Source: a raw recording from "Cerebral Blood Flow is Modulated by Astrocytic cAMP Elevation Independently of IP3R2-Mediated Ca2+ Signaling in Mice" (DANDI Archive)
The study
Astrocytes wrap the brain's blood vessels. The authors ask whether raising astrocyte cAMP changes vessel diameter, and whether this needs calcium release through the IP3 receptor type 2 (IP3R2). Mouse cortical astrocytes express bPAC, a bacterial enzyme that makes cAMP under blue light, delivered by AAV.

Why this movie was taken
It is one of many recordings in wild-type and IP3R2 knockout mice; nobody chose it for what it shows and it may be uneventful. An awake 14-week-old female knockout is filmed from above over somatosensory cortex with a one-photon macroscope. Left: fluorescence of a red astrocyte calcium indicator (brighter when calcium rises); vessels are dark, single cells not resolved. Right: smoothed change from the first 14 s (mid-grey none, white brighter, black dimmer; ±20%). Blue light is on from 14.2 to 15.2 s; the even flash then is light leaking into the camera. The clip is an excerpt, 0 to 89.4 s, 150 frames about 0.6 s apart, each averaging three raw frames. Blood volume, movement and bleaching also change brightness; motion and bleaching are not corrected. Spatial scale not recorded.

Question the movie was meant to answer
In a mouse lacking IP3R2, do the fluorescence over the cortex or the appearance of the vessels change after the blue-light pulse, and if so where, when and in which direction?

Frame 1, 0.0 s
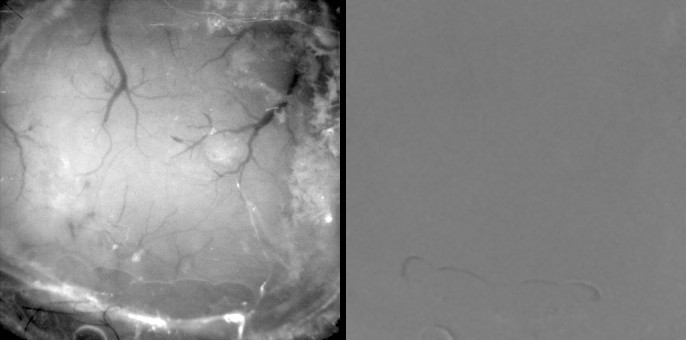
Astrocytes in this awake mouse's somatosensory cortex tile the tissue and press their endfeet against its vessels, where they can influence the smooth muscle and pericytes that set vessel diameter. The pial vessels branch as dark trees because haemoglobin absorbs light and blood carries no indicator, while the glow between them is pooled calcium-indicator signal from many astrocytes. Whether each trunk is an artery or a vein cannot be settled here.

In astrocytes generally, Gq-coupled receptors generate IP3, which opens IP3R2 on the endoplasmic reticulum and releases calcium. This knockout lacks that main route, though calcium entry across the membrane and other stores remain possible. Blue light will make bPAC convert ATP to cAMP, bypassing receptors. If cAMP can act on vessels without IP3R2-dependent release, vessel calibre or blood volume could still change; more blood would also absorb light and dim the cortex without any fall in calcium.

For now the system is at rest before stimulation. The change map is nearly uniform over the cortex, including the close-up, so astrocyte calcium and blood volume sit near their baseline average, which includes this moment. Only a scalloped edge near the window margin leaves thin outlines, probably a slight shift of that boundary rather than astrocyte activity.

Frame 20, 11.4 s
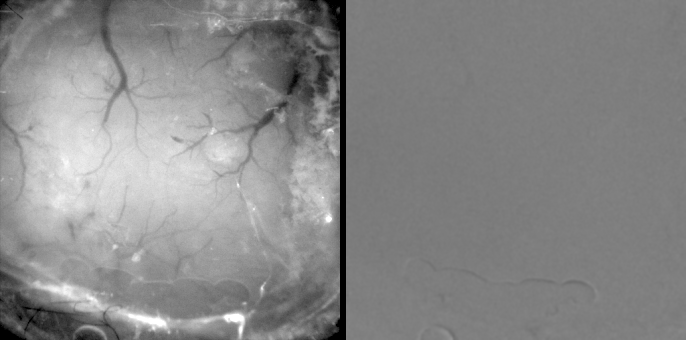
Astrocytes and vessels stay at rest, with no sustained change in calcium signal or vessel calibre before the light pulse. What this stretch shows is how much an unstimulated awake cortex wavers: the whole field, margins included, is about 1% dimmer near 3.6 s, up to 1.6% brighter from 4.8 to 6.6 s, and back close to baseline by 11.4 s.

The vessels take part. At 4.8 s both large trunks, the forked one beside the round pale patch and the other one over the brightest labelling, turn faintly pale together with a small vessel at the window's edge, after being very slightly darker at 3.6 s; the paling fades over the next two seconds. Spontaneous changes in arterial tone or blood volume could do this, since less blood absorbs less light and would lighten tissue and trees together. The scalloped boundary brightens sharply only at 6.0 s, after the trees have paled, but a brain movement or focus shift may still contribute. No patch of astrocytes brightens on its own. A response to cAMP would have to outlast or exceed these wobbles.

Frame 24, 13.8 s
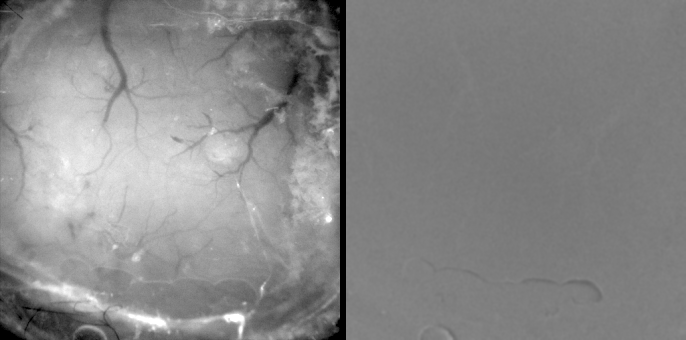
Astrocytes and vessels reach the end of the rest period without a sustained response, so 13.8 s is the last view before blue light makes bPAC start producing cAMP. The cortex is marginally dimmer around 12.6 to 13.2 s and has partly recovered by 13.8 s, with no separate patch of astrocyte calcium rising or falling.

The forked trunk darkens along its length at 12.6 s, fades into the background by 13.2 s and is faintly lighter than its average at 13.8 s, when the other large trunk lightens slightly too. A single dark line, rather than paired bright and dark edges, hints at more absorbing blood or a focus change more than a sideways shift. Reversal within about a second is quick for a change in smooth-muscle tone, so breathing, pulsation or brain movement is probably involved. The scalloped boundary's dark edge strengthens meanwhile, consistent with slight movement. Brief vessel flickers like these therefore cannot count as cAMP responses later.

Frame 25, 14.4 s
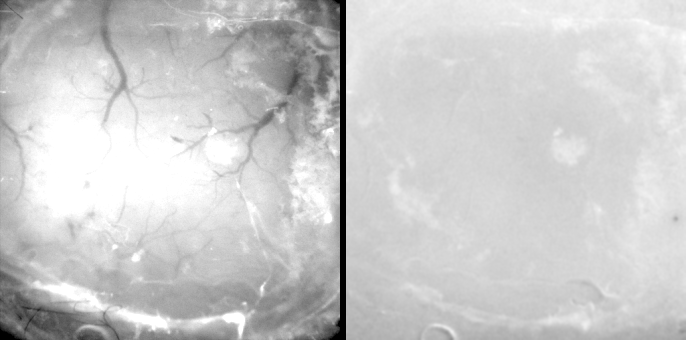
Blue light is now on, so bPAC in the astrocytes should be converting ATP to cAMP, although nothing in this frame reports cAMP directly. In neurons bPAC raises cAMP within about a second of a flash and the effect halves over roughly ten seconds [PMC8522238], so cAMP probably has only begun to build up.

The whole field jumps about 14% brighter within one frame, including the window margins, and this is the stimulation light leaking into the camera rather than astrocyte calcium. The round patch beside the forked trunk, an irregular patch within the bright labelling and the ragged tissue along the margins gain most, but they were already pale before the pulse. They probably scatter more of the blue light or fluoresce under it, so they are not evidence of local astrocyte activation.

The large trunks keep their course and show no obvious change in calibre. A calcium or vascular response can only be judged once the light is off.

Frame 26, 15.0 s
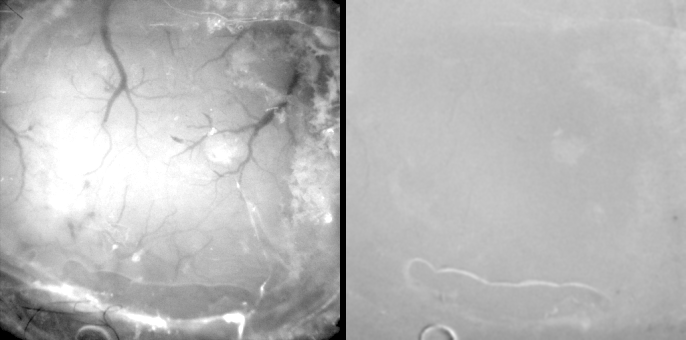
The astrocytes have had less than a second of blue light, so bPAC is probably still raising cAMP, but neither calcium nor vessels show a response that can be attributed to it. The field loses part of its brightness gain everywhere at once. Because the pulse runs to 15.2 s, this frame probably averages lit and unlit exposures, and the fall is best read as less light leaking into the camera, not astrocytes losing calcium. The round patch fades along with the field, supporting the earlier reading that it scatters or fluoresces under blue light.

The pial vessels hold their calibre: the forked trunk and its daughters keep the same width and course, and finer branches reappear only because the glare has eased. Meanwhile the scalloped boundary brightens sharply and the ring at the window margin gains paired bright and dark edges. That fits a small movement, perhaps the mouse reacting to the flash, though similar changes occurred before stimulation.

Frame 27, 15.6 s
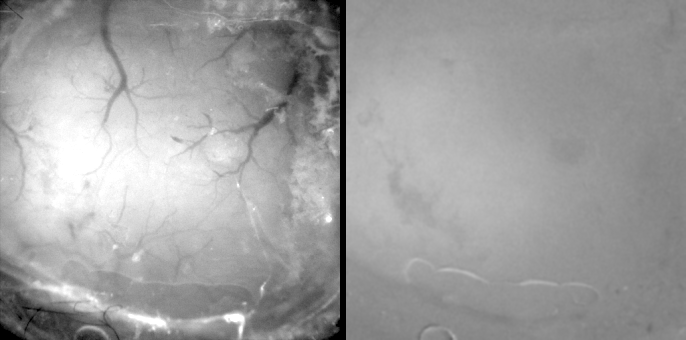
With the blue light off, the cortex keeps a rise in indicator signal of about 8% where labelling is bright, the first change that the leak may not explain. The rise is regional: strongest over the brightly labelled cortex around the other large trunk, about 3% beside the forked trunk, and small at the window margins, where leaked light had also raised the signal.

Astrocyte calcium could be rising by a route other than IP3R2, since cAMP should still be accumulating. But some red calcium indicators brighten after blue light without any calcium change: calcium-free R-GECO1 does so and relaxes with a half-life near 0.6 s [PMC3586699]. A step this prompt fits that equally well. How it decays or grows should help separate them.

Two areas rise less than their surroundings: the round patch, and the irregular patch within the bright labelling. Both were pale at rest and gained extra brightness during the pulse, so they probably hold little responsive indicator and owe their brightness to scatter or autofluorescence. The pial trunks hold their calibre, so no vascular response is visible yet.

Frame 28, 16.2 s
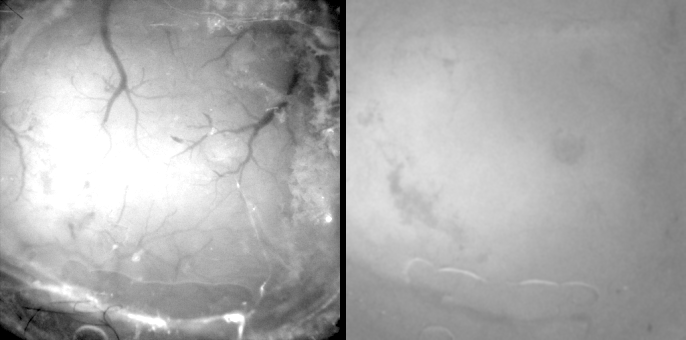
Astrocyte calcium is now probably rising: the indicator signal climbs to about 13% over the bright labelling, from 8% at 15.6 s, although the blue light has been off for about a second. Leaked light cannot grow after the pulse, and blue-light activation of the indicator would normally fade, so this growth favours calcium, though indicator kinetics could contribute. The rise spreads smoothly across the brightly labelled cortex around the other large trunk and beyond its tips, and is weaker toward the forked trunk and margins, so it may follow indicator and perhaps bPAC expression.

Without IP3R2, cAMP could promote calcium entry across the membrane or release from other stores, but these frames cannot identify the route. Constriction could brighten tissue by removing absorbing blood, yet the trunks neither narrow nor change against the tissue beside them. The irregular patch brightens too, but lags its surroundings, so its contrast deepens; few responsive astrocytes under scattering or autofluorescent tissue would explain this.

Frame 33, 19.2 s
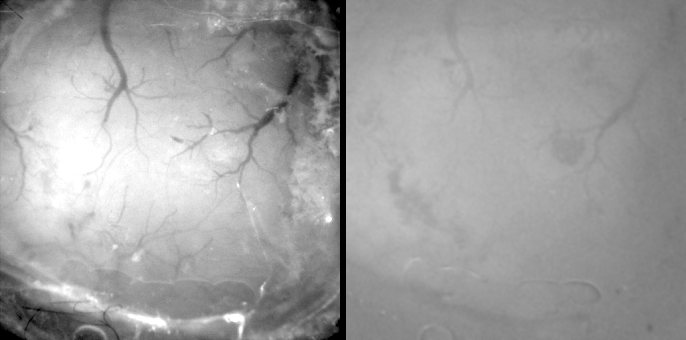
The vessels now appear to take on more blood as the astrocyte signal subsides. The indicator rise peaks near 15% from 16.8 to 17.4 s, about two seconds after the light, then falls quickly, most where it had risen most, and a little over half remains at 19.2 s. Astrocyte calcium is probably declining, although extra haemoglobin absorption could contribute to the loss.

As this fall begins, the other large trunk emerges as a dark tree against the tissue, followed by the forked trunk at about 18.0 s. Both are clear with their daughters at 18.6 s; by 19.2 s the first tree is weaker while the forked trunk stays distinct. These continuous dark lines exceed and outlast the pre-pulse flickers. They are not just unlabelled vessels failing to follow the tissue, because at the peak the trunks had brightened in step with their flanks. They fit dilation or greater blood volume, without IP3R2. cAMP-driven signalling from astrocytes could relax smooth muscle, but arousal by the flash remains possible, and blue light alone dilates arterioles in mice without light-sensitive proteins [PMC5290324]. The scalloped boundary only fades slowly, so movement is less likely. No widening is measurable in the raw view.

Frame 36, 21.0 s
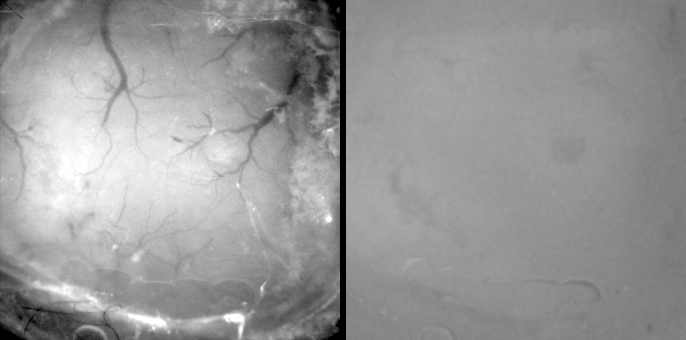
The vessels return toward their resting appearance while the astrocyte signal keeps subsiding. The other large tree is almost gone by 19.8 s and the forked trunk by 20.4 s, so the vascular episode lasted only about three seconds. This fits a brief dilation or blood-volume pulse relaxing back. cAMP probably outlasts the light, so a response this short need not be driven directly by it; arousal by the flash or a direct light effect on the vessels remains a real alternative. Raw trunk calibre stays unchanged to the eye.

The cortex keeps dimming gradually, but at 21.0 s it still holds 4 to 5% over the bright labelling, about a third of its peak and well above the resting wobble, with less toward the forked trunk. Because pial absorption is easing meanwhile, falling calcium or indicator recovery explains this better than more surface blood, although capillary blood could lag. The irregular and round patches lose contrast as their surroundings fall, which supports the view that they mostly responded less, rather than losing calcium themselves.

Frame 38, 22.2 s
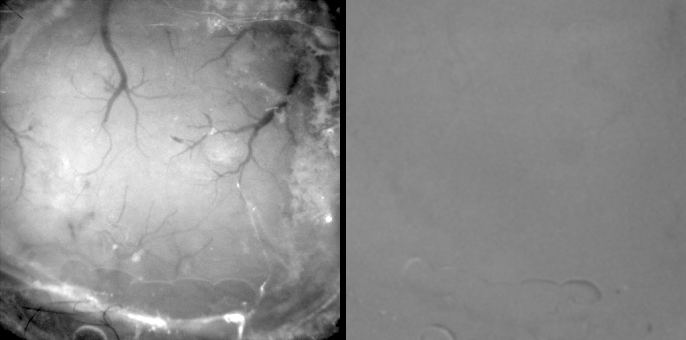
The astrocyte indicator signal completes most of its return, and by 22.2 s the cortex is back near its pre-pulse level, about seven seconds after the light ended. The fall is smooth and shared across the field, with only a trace of extra signal left on the brightly labelled side. Astrocytes are probably clearing calcium through membrane and endoplasmic reticulum pumps, which do not need IP3R2, though slow indicator recovery or rising capillary blood would dim the tissue similarly.

The irregular and round patches almost dissolve into their surroundings by 22.2 s. Their contrast disappears as the surrounding tissue falls to meet them, which further supports weak responsiveness rather than local calcium loss.

Neither trunk reappears as a dark or pale tree, and raw calibre looks unchanged, so the brief vascular episode has not resumed. If cAMP is still raised, it is not holding either signal up; a later undershoot below baseline would point more toward blood volume or bleaching.

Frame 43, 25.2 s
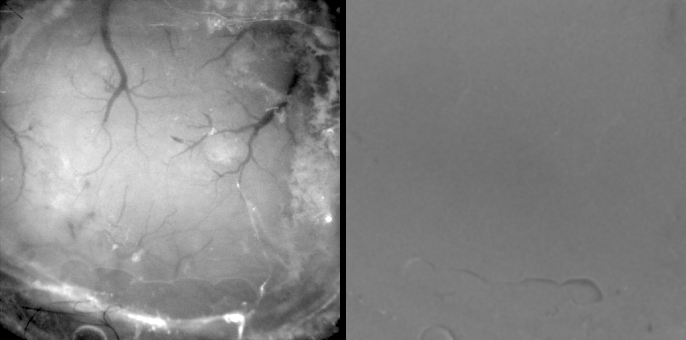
The cortical signal now slips slightly below its pre-pulse level, a shallow undershoot that builds from about 23.4 s and reaches roughly 2% at 25.2 s across the central, well-labelled cortex, with less at the margins. Astrocyte calcium may be dipping below rest, but more blood in the capillary bed would absorb light and dim the tissue the same way. Bleaching should be more gradual, so it is unlikely to explain this alone. The drop is not far above the resting wobble and needs to persist to count.

Both large trunks and the small vessel at the window's edge turn faintly pale together from 23.4 to 24.6 s, the reverse of the earlier darkening, and have partly faded by 25.2 s. This could be slight constriction rebounding after dilation, but it is no stronger than the paling at 4.8 s, before any blue light, so a spontaneous dip in blood volume explains it equally well. The scalloped boundary changes little, so movement is a weaker explanation. Raw calibre looks unchanged.

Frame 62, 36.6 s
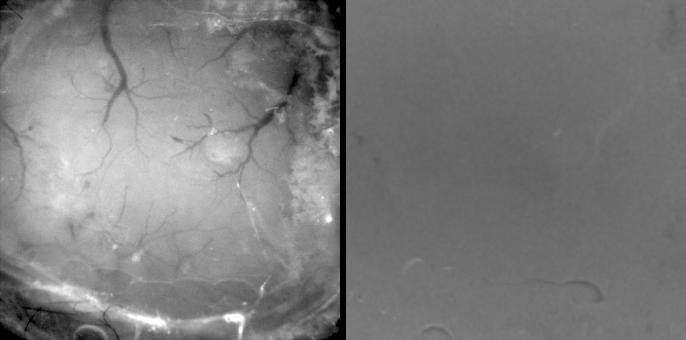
The pial vessels now alternate between carrying less blood and returning to rest, and the cortex swings with them. The tissue first dims further, to about 4% below baseline at 27.6 s. It then climbs back to within about 1% by 30.0 s as both large trunks and the small vessel at the window's edge turn pale, most clearly at 28.8 to 29.4 s. The trees fade through 31.2 s, and at 33.0 s they have vanished and the tissue is 4% down again. They reappear more clearly with their daughters at 34.8 to 35.4 s, with the tissue partly recovered, and nearly disappear by 36.6 s as it dims once more.

Pale trees with brighter tissue, then no trees with dim tissue, is what a shared fall and rise in blood volume would produce, as fluctuating arterial tone does in awake mice. The scalloped boundary flips bright at 28.2 s, so movement or refocusing may exaggerate the first episode, but it barely changes between 33.0 and 34.8 s, when the second begins. Raw calibre shows no clear change. The near-complete recovery at 30.0 s means bleaching alone cannot account for the undershoot; any lasting remainder could be bleaching or lower astrocyte calcium. Nothing ties either directly to cAMP.

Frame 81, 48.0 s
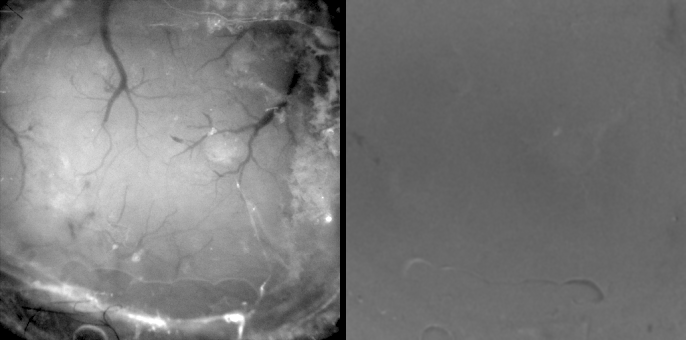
The pial vessels lose blood once more and refill, and the tissue then drops to a deeper undershoot. Both large trunks and their daughters turn pale together at 38.4 to 39.0 s, and the tissue brightens with them. By 40.2 s the pale trees are almost gone and the whole field, margins included, has dimmed by 2 to 3% in about a second, to 5 to 6% below baseline over the central cortex. Weak paling of both trunks returns at 41.4 to 42.0 s, and faint traces remain to 48.0 s. Shared timing across separate trees, tissue and margins fits a fall and rebound in blood volume, perhaps vasomotion or a change in arousal.

The tissue recovers only slightly, to just under 5% below baseline at 48.0 s. The offset stays deepest over the central, well-labelled cortex and shallower at the margins. The round and irregular patches, which gained less after the pulse, now lose less than their surroundings. This fits a loss that follows responsive indicator: lower astrocyte calcium or bleaching, though the abrupt step at 40.2 s points to blood as well. No second calcium rise appears by 48.0 s, and raw trunk calibre looks unchanged.

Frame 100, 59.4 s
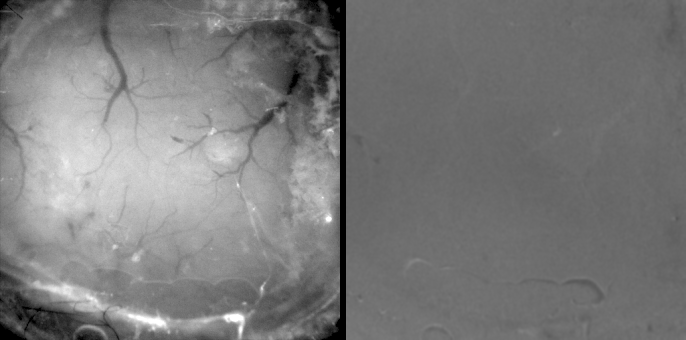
The pial vessels go through several brief low-blood episodes and the tissue undershoot stops deepening. Both large trunks and the small vessel at the window's edge turn pale together at 48.6 s, again and most clearly at 51.6 s, at 54.6 to 55.2 s and weakly at 58.8 s, and are nearly absent at 53.4 s and 57.6 s. The tissue lightens with each episode and is dimmest at 57.6 s, when no clear tree remains. This repeats the earlier pairing of pale vessels with brighter tissue, so shared blood volume still best explains the fast wobble. Repeats some 3 to 4 s apart fall at the fast edge of the 0.05 to 0.25 Hz band used to study vasomotion in awake mice [PMC12361817], so arousal, breathing or movement may add to changes in arterial tone. Coming long after the pulse, they need no timed cAMP response.

The cortex remains a few percent below baseline, but at 59.4 s it is slightly less dim than at 48.0 s. Steady bleaching alone should have deepened the offset, so it looks insufficient, although rising signal or falling blood volume could mask it. Lower astrocyte calcium or more capillary blood remain possible. No second calcium rise appears, and raw trunk calibre looks unchanged.

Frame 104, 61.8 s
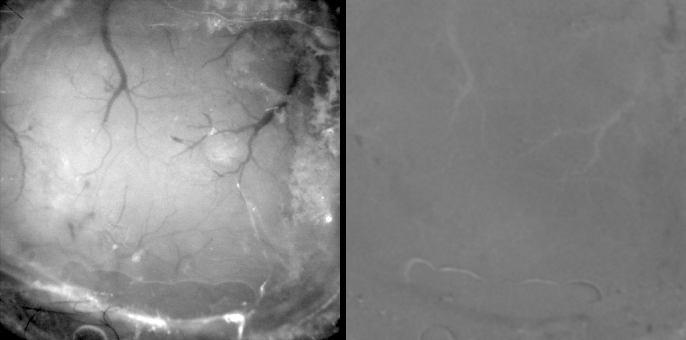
The pial vessels enter another low-blood episode, and the tissue recovers much of its undershoot with them. From 60.6 s the forked trunk, the other large trunk and their daughters turn pale, and both trees are clearest at 61.8 s. Over the same second or two the cortex brightens smoothly, from about 3% to less than 1% below its pre-pulse level around the other trunk, with about 2% of deficit left near the forked trunk. Arterial constriction, from vasomotion or a change in arousal, would probably thin the absorbing blood in both compartments.

A recovery this quick shows that bleaching cannot explain all of the offset and suggests that extra blood caused much of it. A small astrocyte calcium rise could add to the brightening, but would not by itself explain pale trunks. The scalloped boundary also changes, its bright edge strengthening as its dark edge weakens, so slight movement or refocusing may contribute. Raw calibre looks unchanged, and nothing links this late episode to cAMP.

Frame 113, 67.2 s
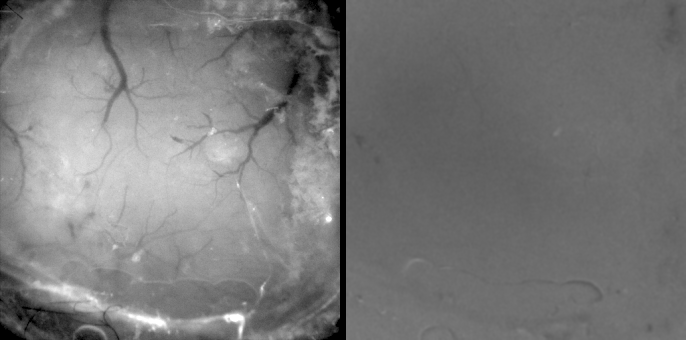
The vessels swing from a low-blood state back toward rest, and the cortex around the other large trunk dims below its pre-pulse level again. At 62.4 s both trees are pale and the tissue has come back to within about 1% of its resting level. The tissue then darkens unevenly through 66.0 s while the other trunk's paling weakens and the forked trunk stays clearly pale. By 67.2 s both pale trees have gone, at most a faint dark thread follows the other trunk and one daughter, and a broad patch of tissue has dimmed by a further 2% within about a second.

Arterial relaxation after constriction, refilling pial and capillary vessels with absorbing blood, would explain both changes. The dimming is regional, strongest around the other trunk and milder around the forked trunk, so local blood volume may be rising, though a fall in astrocyte calcium could add to it. The trees only return to their resting contrast, so a true gain in pial blood is not established. The tissue shifts very slightly at 62.4 to 63.0 s, but the scalloped boundary changes little between 66.0 and 67.2 s, so movement is a weak explanation for the drop. Coming some 50 s after the pulse, this resembles ongoing vasomotion or arousal more than a cAMP response.

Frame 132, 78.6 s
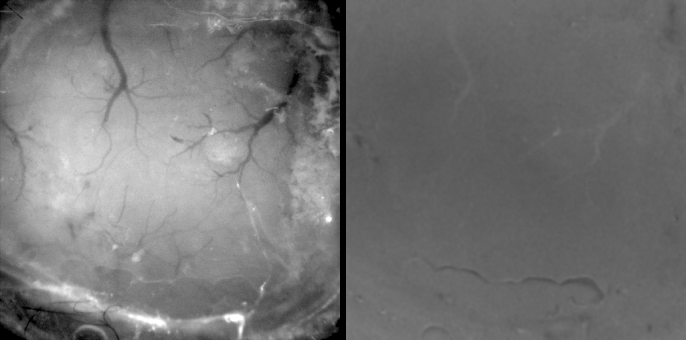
The cortex sinks to more than 6% below its resting level, the deepest dimming so far, while the pial vessels swing back to a low-blood state and then waver. The tissue falls from about 4.6% down at 67.2 s to 6.4% at 69.0 s, most around the other large trunk and across the central cortex, and then holds between about 5.5 and 6.7%. Both trees are pale again from 69.6 s, clearest at 70.8 s, weak at 73.2 s, pale at 75.0 s, nearly absent at 76.8 s and pale at 78.6 s. Repeats about 4 s apart are quicker than the roughly 0.1 Hz usually described for spontaneous vasomotion, so arousal or movement may be adding to changes in arterial tone.

The tissue lightens by only about 1% when the trees pale, and the trees were already paling while it was near its dimmest. Surface blood therefore does not account for the sustained deficit: capillary blood, lower astrocyte calcium or bleaching could. The round patch again loses less than its surroundings, favouring a loss that follows responsive indicator. The scalloped boundary's bright edge gradually gives way to a dark one, so a slow drift in position or focus may also contribute. No second calcium rise appears, and raw trunk calibre looks unchanged.

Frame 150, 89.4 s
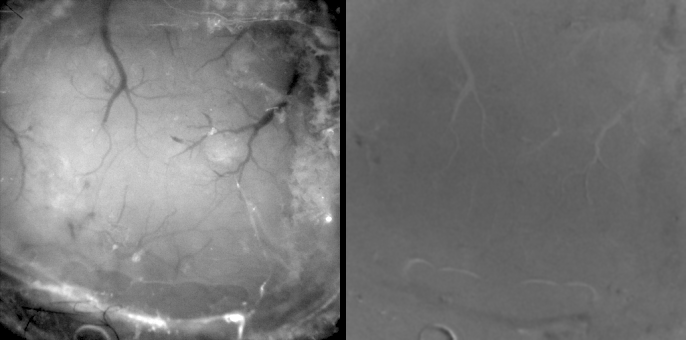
The pial vessels lose blood again as the clip ends, while the cortex keeps most of its deficit. Both trees are weak at 81.6 to 82.2 s, pale briefly at 82.8 to 83.4 s, weaken again at 84.6 s, then pale strongly: by 86.4 to 87.0 s the trunks and fine daughters stand out, and they stay pale at 89.4 s, which fits constriction or reduced blood volume. The scalloped boundary begins to flip from dark to bright at 88.2 s and is bright at 88.8 s, after the trees have paled, but the window-margin ring shows edges from 87.6 s and the tissue shifts slightly then, so movement or refocusing may exaggerate the last second or two. The central tissue lightens by about 1.5% as the trees pale, yet ends 5% below its resting level, so surface blood alone does not explain its offset; bleaching, capillary blood or lower astrocyte calcium could.

Across the recording, the clearest change after the pulse in this IP3R2 knockout is a brief indicator rise, followed by short-lived vessel darkening that suggests more blood. Later swings look spontaneous. Without a control lacking bPAC, neither early change can be assigned to cAMP.

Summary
Cortical astrocytes contact vessels through endfeet, and bPAC lets blue light raise their cAMP without receptors. The calcium indicator glows from many pooled astrocytes, while haemoglobin darkens vessels and tissue. At rest (0 to 13.8 s) the cortex wavered by up to 1.6%, and both large pial trees paled briefly at 4.8 s. During the pulse (14.4 to 15.0 s) leaked light masked any response. Indicator signal then stood about 8% above baseline at 15.6 s, peaked near 15% from 16.8 to 17.4 s in brightly labelled cortex, still held a third of that at 21.0 s, and was nearly back by 22.2 s. Calcium probably rose and was cleared, although indicator photoactivation may contribute. As it fell, both trees darkened, most clearly at 18.6 s, and recovered by about 20.4 s, consistent with a brief gain in blood. From 23.4 s the tissue slipped below baseline. It swung back to within about 1% at 30.0 s and 62.4 s, fell to more than 6% down from 69 s, and ended 5% down. Meanwhile the trees paled repeatedly, probably through fluctuating tone or blood volume, with movement contributing. Raw trunk calibre never visibly changed.

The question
Partly answered. In this IP3R2 knockout, fluorescence rose across the cortex after the pulse, above baseline at 15.6 s and higher at 16.2 s, peaking near 17 s and returning by 22.2 s; margins and the round and irregular pale patches rose less. Vessel appearance also changed: both trees darkened briefly, clearest at 18.6 s, then turned intermittently pale from 23.4 s to 89.4 s, as they had done more weakly before the pulse. The later tissue change was a fluctuating dimming. The movie does not show measurable dilation or constriction, since trunk widths stay alike throughout. Nor does it show that cAMP caused the changes. Other recordings from the dataset (a second one of this mouse, two other knockouts and one wild type) show a post-pulse rise peaking at nearly the same time, though much smaller in this mouse's second recording. Darker trunks near 18 to 18.6 s also appear in the three of them examined for it, weakly in this mouse's second recording. That suggests the early changes are tied to the pulse and do not need IP3R2, but all these mice carry bPAC, so light artefact, direct light effects on vessels and arousal stay open.

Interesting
1. Both trees darkened as the indicator rise was already falling. The signals may be sequential, with blood volume following astrocyte activity, or both may follow the flash. Contrast with unlabelled vessels is a poor explanation, because at the peak the trunks had brightened in step with the tissue beside them. Blue light alone dilates arterioles in mice without light-sensitive proteins [PMC5290324]. Confidence is moderate for the order, low for the link. Repeated pulses in bPAC-free knockouts, with pupil tracking and two-photon diameter measurements, would test it.

2. Separate trees paled together, for example at 29, 35, 39, 51.6 and 62 s, usually with brighter tissue. A shared drive, such as arousal acting on arterial tone, could synchronise them. Confidence is high for recurrence, low for cause. Haemoglobin-reflectance imaging, motion correction and longer baselines would separate blood from movement.

3. The late deficit was deepest in well-labelled cortex, and the two pale patches lost less. Responsive indicator may bleach, or astrocyte calcium may settle lower; near-recoveries at 30.0 and 62.4 s show that bleaching is not the whole cause, and blood probably adds. The steady part of the vessel paling may be vessels dimming less than tissue. Confidence is low. A no-pulse recording and a calcium-insensitive red fluorophore would help.

